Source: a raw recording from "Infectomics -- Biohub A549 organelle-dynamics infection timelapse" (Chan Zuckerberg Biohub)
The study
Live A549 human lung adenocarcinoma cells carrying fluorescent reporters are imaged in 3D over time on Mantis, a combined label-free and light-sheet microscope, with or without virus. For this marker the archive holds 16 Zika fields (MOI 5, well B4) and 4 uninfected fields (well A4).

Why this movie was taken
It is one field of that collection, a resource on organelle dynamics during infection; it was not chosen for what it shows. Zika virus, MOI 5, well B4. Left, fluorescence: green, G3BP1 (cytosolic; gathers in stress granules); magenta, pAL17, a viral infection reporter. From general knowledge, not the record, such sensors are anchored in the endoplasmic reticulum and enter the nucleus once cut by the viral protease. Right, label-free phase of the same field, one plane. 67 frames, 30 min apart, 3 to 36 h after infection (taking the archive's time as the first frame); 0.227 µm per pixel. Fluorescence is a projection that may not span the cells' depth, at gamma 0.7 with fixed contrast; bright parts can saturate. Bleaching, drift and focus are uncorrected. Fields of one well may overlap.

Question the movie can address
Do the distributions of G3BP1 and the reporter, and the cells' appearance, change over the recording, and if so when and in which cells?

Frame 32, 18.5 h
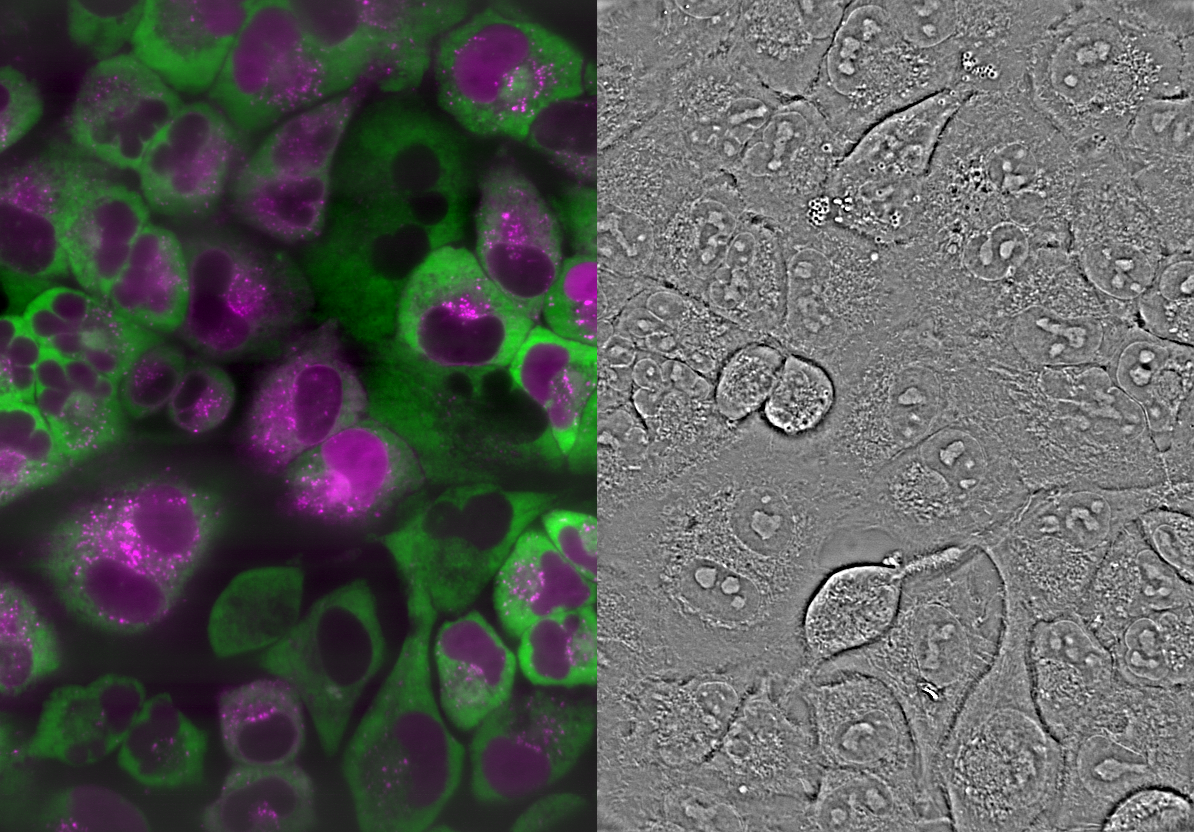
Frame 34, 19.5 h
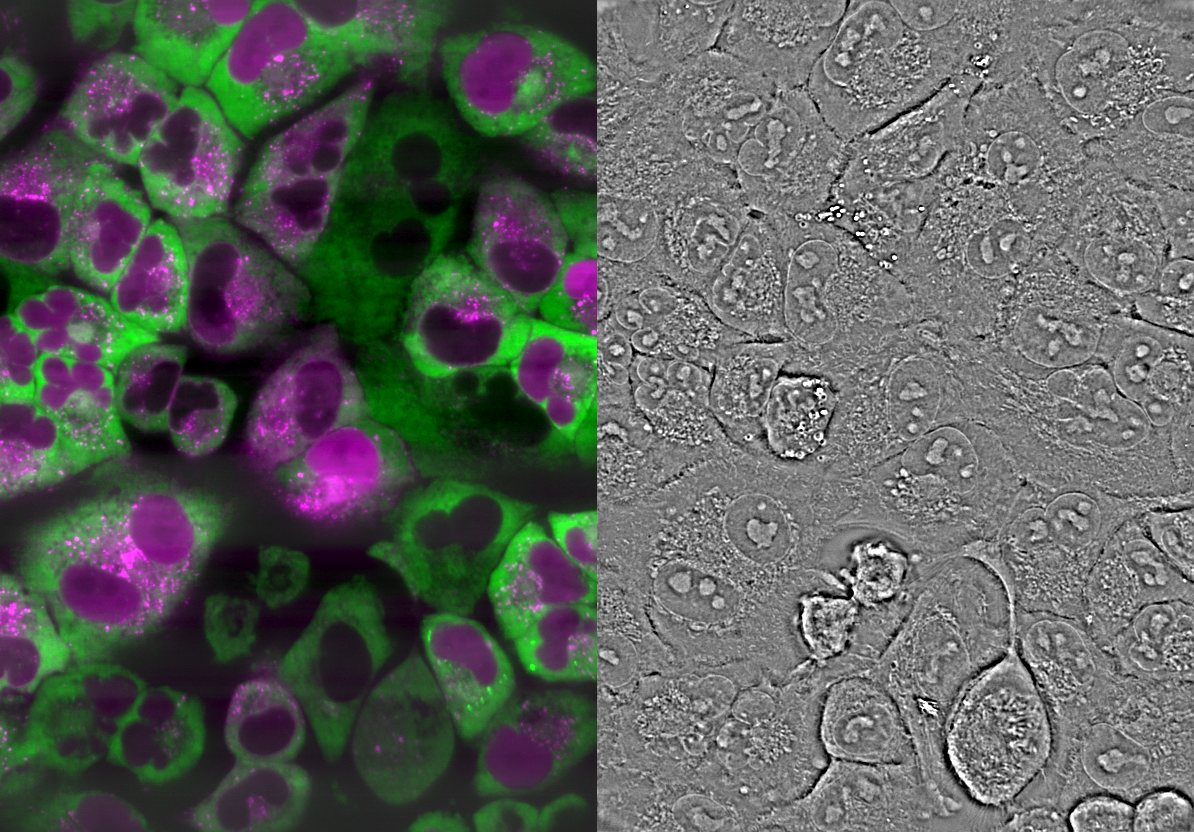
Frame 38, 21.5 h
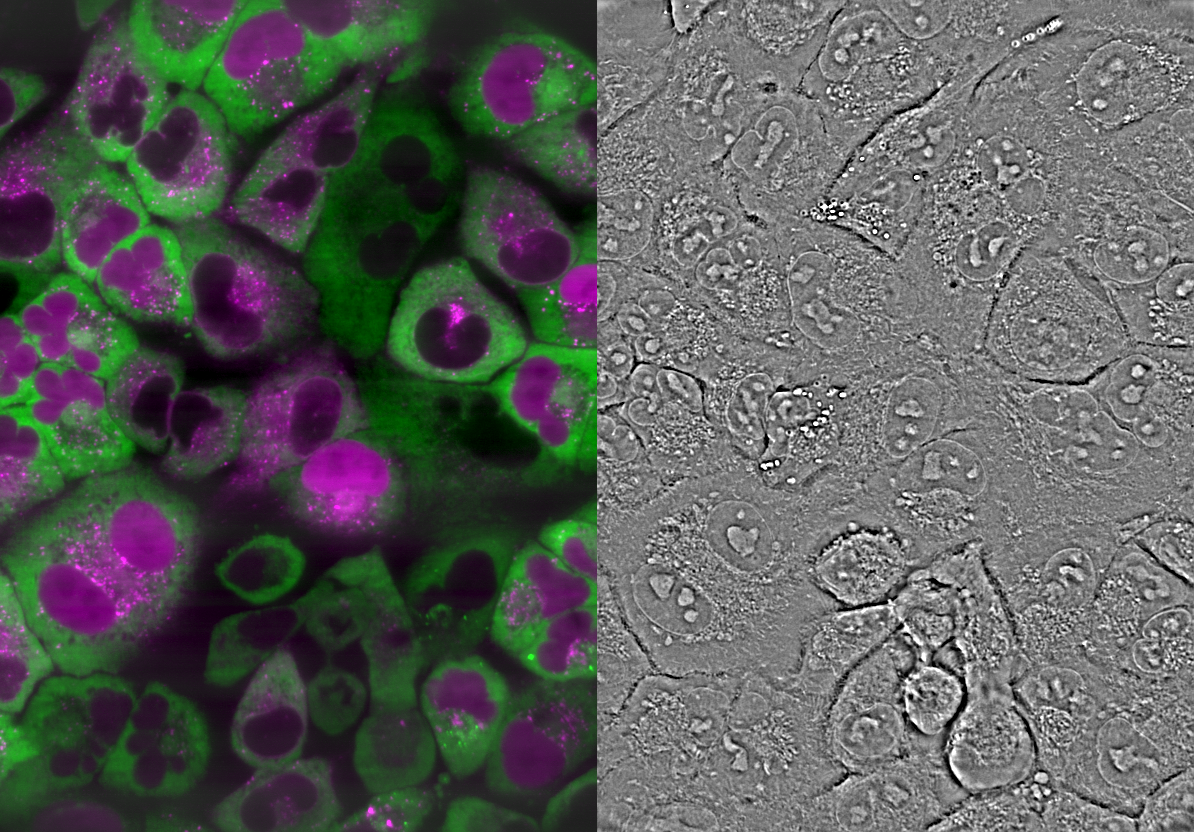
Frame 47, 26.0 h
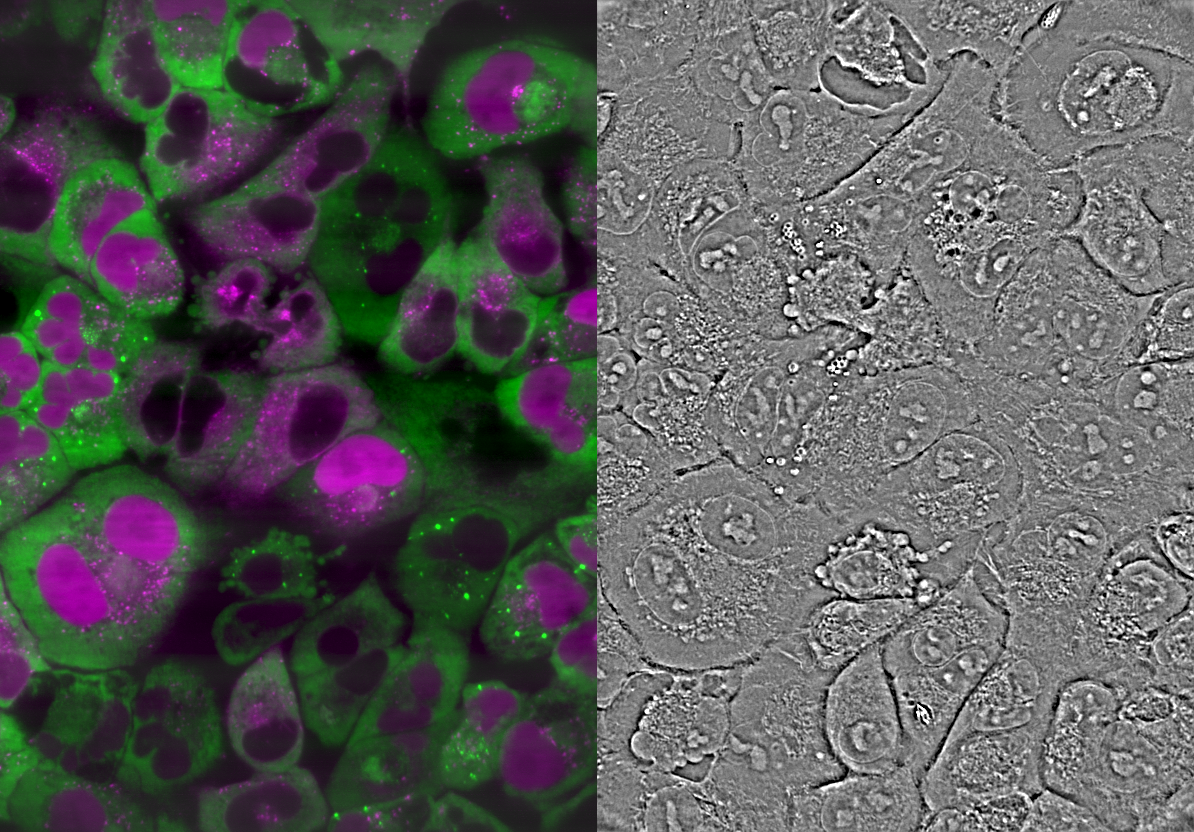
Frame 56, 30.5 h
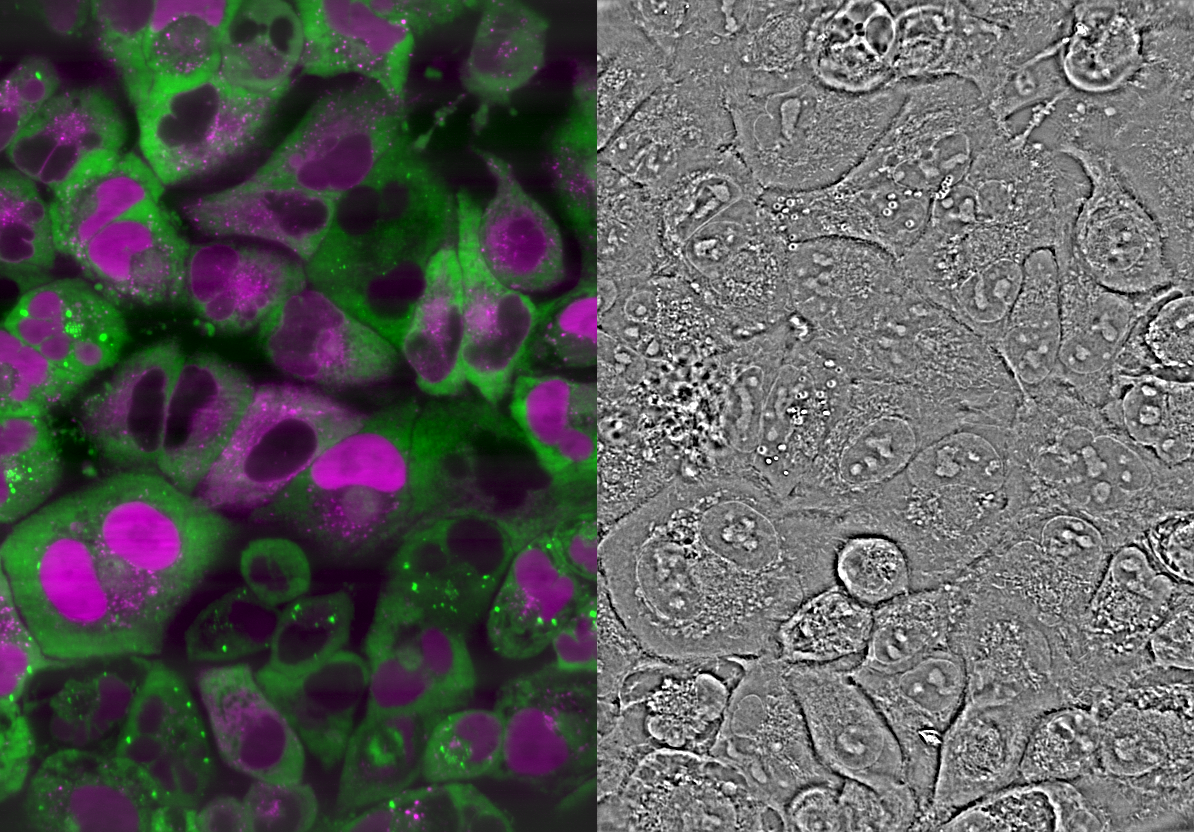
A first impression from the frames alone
Some G3BP1 spots look hollow, as rings rather than filled granules. Seen: in the close-ups from about 23.5 to 26.5 h several spots in these cells have a bright rim and darker centre, while spots in the multinucleate cell look filled. The notes treat all spots as stress granules. Known: stress granules are usually filled condensates; G3BP1 can associate with lysosomal membranes, and condensates can assemble on damaged endolysosomes. Inference: rings could be G3BP1 coating a vesicle, lysosome or lipid droplet, or a hollow condensate, so a different process from translation arrest. They are only a few pixels wide, so defocus, sharpening or reconstruction could create rings.

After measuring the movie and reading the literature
Infected-cell G3BP1 spots look solid, not ringed
In Zika-infected lung cells, the bright protein spots reported as hollow rings look like solid dots in the movie's own pixels; the few ring-like marks come mainly from crowded grains near the nucleus, though very small or over-bright shells cannot be ruled out.

The tests that would settle hollowness, raw 3D slices and a lysosome, galectin-3 or lipid marker, cannot be run here. What can be tested is whether rings are visible in this projection, as the first reader said, from 23.5 to 27 h in edge cells with lobed, reporter-filled nuclei.

The spots are real. Bright G3BP1 granules lie in the cytoplasm of these cells and of the multinucleate cell. Their identity as stress granules is inferred.

They look filled. Of 429 bright detections in the edge-cell regions, 11 had a rim over 10% brighter than the centre. I viewed all 11 and found no clear isolated ring: they are grains in or beside a juxtanuclear patch, dots whose computed centre was displaced, or cell borders. The multinucleate cell gave 0 of 81. At matched width, unclipped spots in the two kinds of cell have similar profiles, although few wide multinucleate spots were available.

The measure finds planar rings where they exist: 91 of 96 injected rings of 0.45-0.7 µm radius, and 0 of 136 filled discs. It has blind spots. It found only 4 of 40 planar rings of 0.9 µm radius, none of the small projected shells, and few sum-projected shells at any size. Clipping hides the centre of 47% of compact edge spots. Projection and display could therefore have made true shells look filled; they cannot account for rings, since I see none. My earlier size-restricted counts are withdrawn as ring evidence because that filter discards rings.

One result leans the other way. High-index detections are commoner in infected fields (1.6-3.5%) than in two uninfected ones (0.5-0.8%). The infected examples viewed are mostly clustered grains or neighbouring dots. In the main movie's patch beside the nucleus, which becomes denser from frame 42 to 49, ring-like minima are no commoner than in randomised texture (P 0.69-0.97). The patch may be G3BP1 at Zika replication sites, as reported in fixed Huh7 cells (PMC6613768), but no viral RNA is marked here. Magenta puncta reach the same index more often than green ones (70/2013 v 16/987), so the green channel is not specially ring-like.

How the rings came to be seen is unresolved: ordinary enlargement did not recreate them.

G3BP1 condensates on damaged endolysosomes are known (PMC10686833). This movie neither shows nor excludes that process. No paper accompanies the record, which does not mention spot shape. Nothing new remains, and the finding should be dropped unless raw stacks show otherwise.

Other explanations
(a) Visible rings of radius 0.45-0.7 µm (2-3 px) as a population: would be detected in most cases; 11/429 pass and none looks like a clear ring; about 2%. (b) Real shells hidden by projection, size or clipping: maximum-projected shells of radius 2 px and sum-projected shells of 2-2.5 px were missed every time (0/40, 0/30, 0/36), so true hollowness is untested; but this would not give the visible rings reported; about 4%. (c) Resampling or sharpening of the stills: plausible, but Lanczos and bicubic enlargement did not reproduce it (index >1.1 in at most 1 of 174 compact spots). (d) Reporter overlap tinting the core: median magenta core minus surround -1.8 grey levels, no consistent effect. (e) Defocus doughnuts: high index in 16/987 green and 70/2013 magenta detections; the 12 strongest green ones viewed are not doughnuts; magenta ones were not viewed, so this is open for magenta. (f) Grains arranged around a vesicle within the juxtanuclear patch: no excess over random texture; not excluded.

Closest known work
Nearest: PMC10686833 (opened in passages): G3BP1 granules form beside damaged endolysosomes and plug or wet the membrane. Same protein; differs in macrophages, chemical or bacterial damage, membrane markers and superresolution. PMC6613768 (opened in passages): in Zika-infected Huh7 cells G3BP1 colocalises with dsRNA; about 10% of infected cells had TIA-1 granules at 24 h; fixed cells, no hollow granules in the passages read. PMC10830107 (opened in passages): viral RNAs including Zika undergo G3BP1-dependent condensation; no ring shape in the passages read. PMC8976915 (abstract from search only): granule-like foci in bystander cells with another virus. What is left as new: nothing, because no ring was confirmed.

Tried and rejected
My first statistic (compact spots, half-width <=3 px; checks, and the compact part of 21) excludes most true rings, as a check showed, so those low counts (1/174, 1/441, and the per-movie counts of) are not used as evidence against rings; checks replace them. Early low-threshold survey: 18/453, 3/166 and 4/165 above 1.1 in left-edge, right-edge and multinucleate boxes; includes noise and cluster grains. Ring-minimum finder: 347 hits in frames 40-59, all candidates seen being cluster, borders, holes or spot shoulders; not all viewed. The first reader's refutation test (do magenta puncta show rings too?): index >1.1 in 70/2013 magenta v 16/987 green detections, so green is no more ring-like than magenta; magenta hits not viewed. Tests that cannot be run: slice-by-slice 3D inspection, unclipped cores, LAMP1, galectin-3 or lipid co-imaging. A check produced nothing.

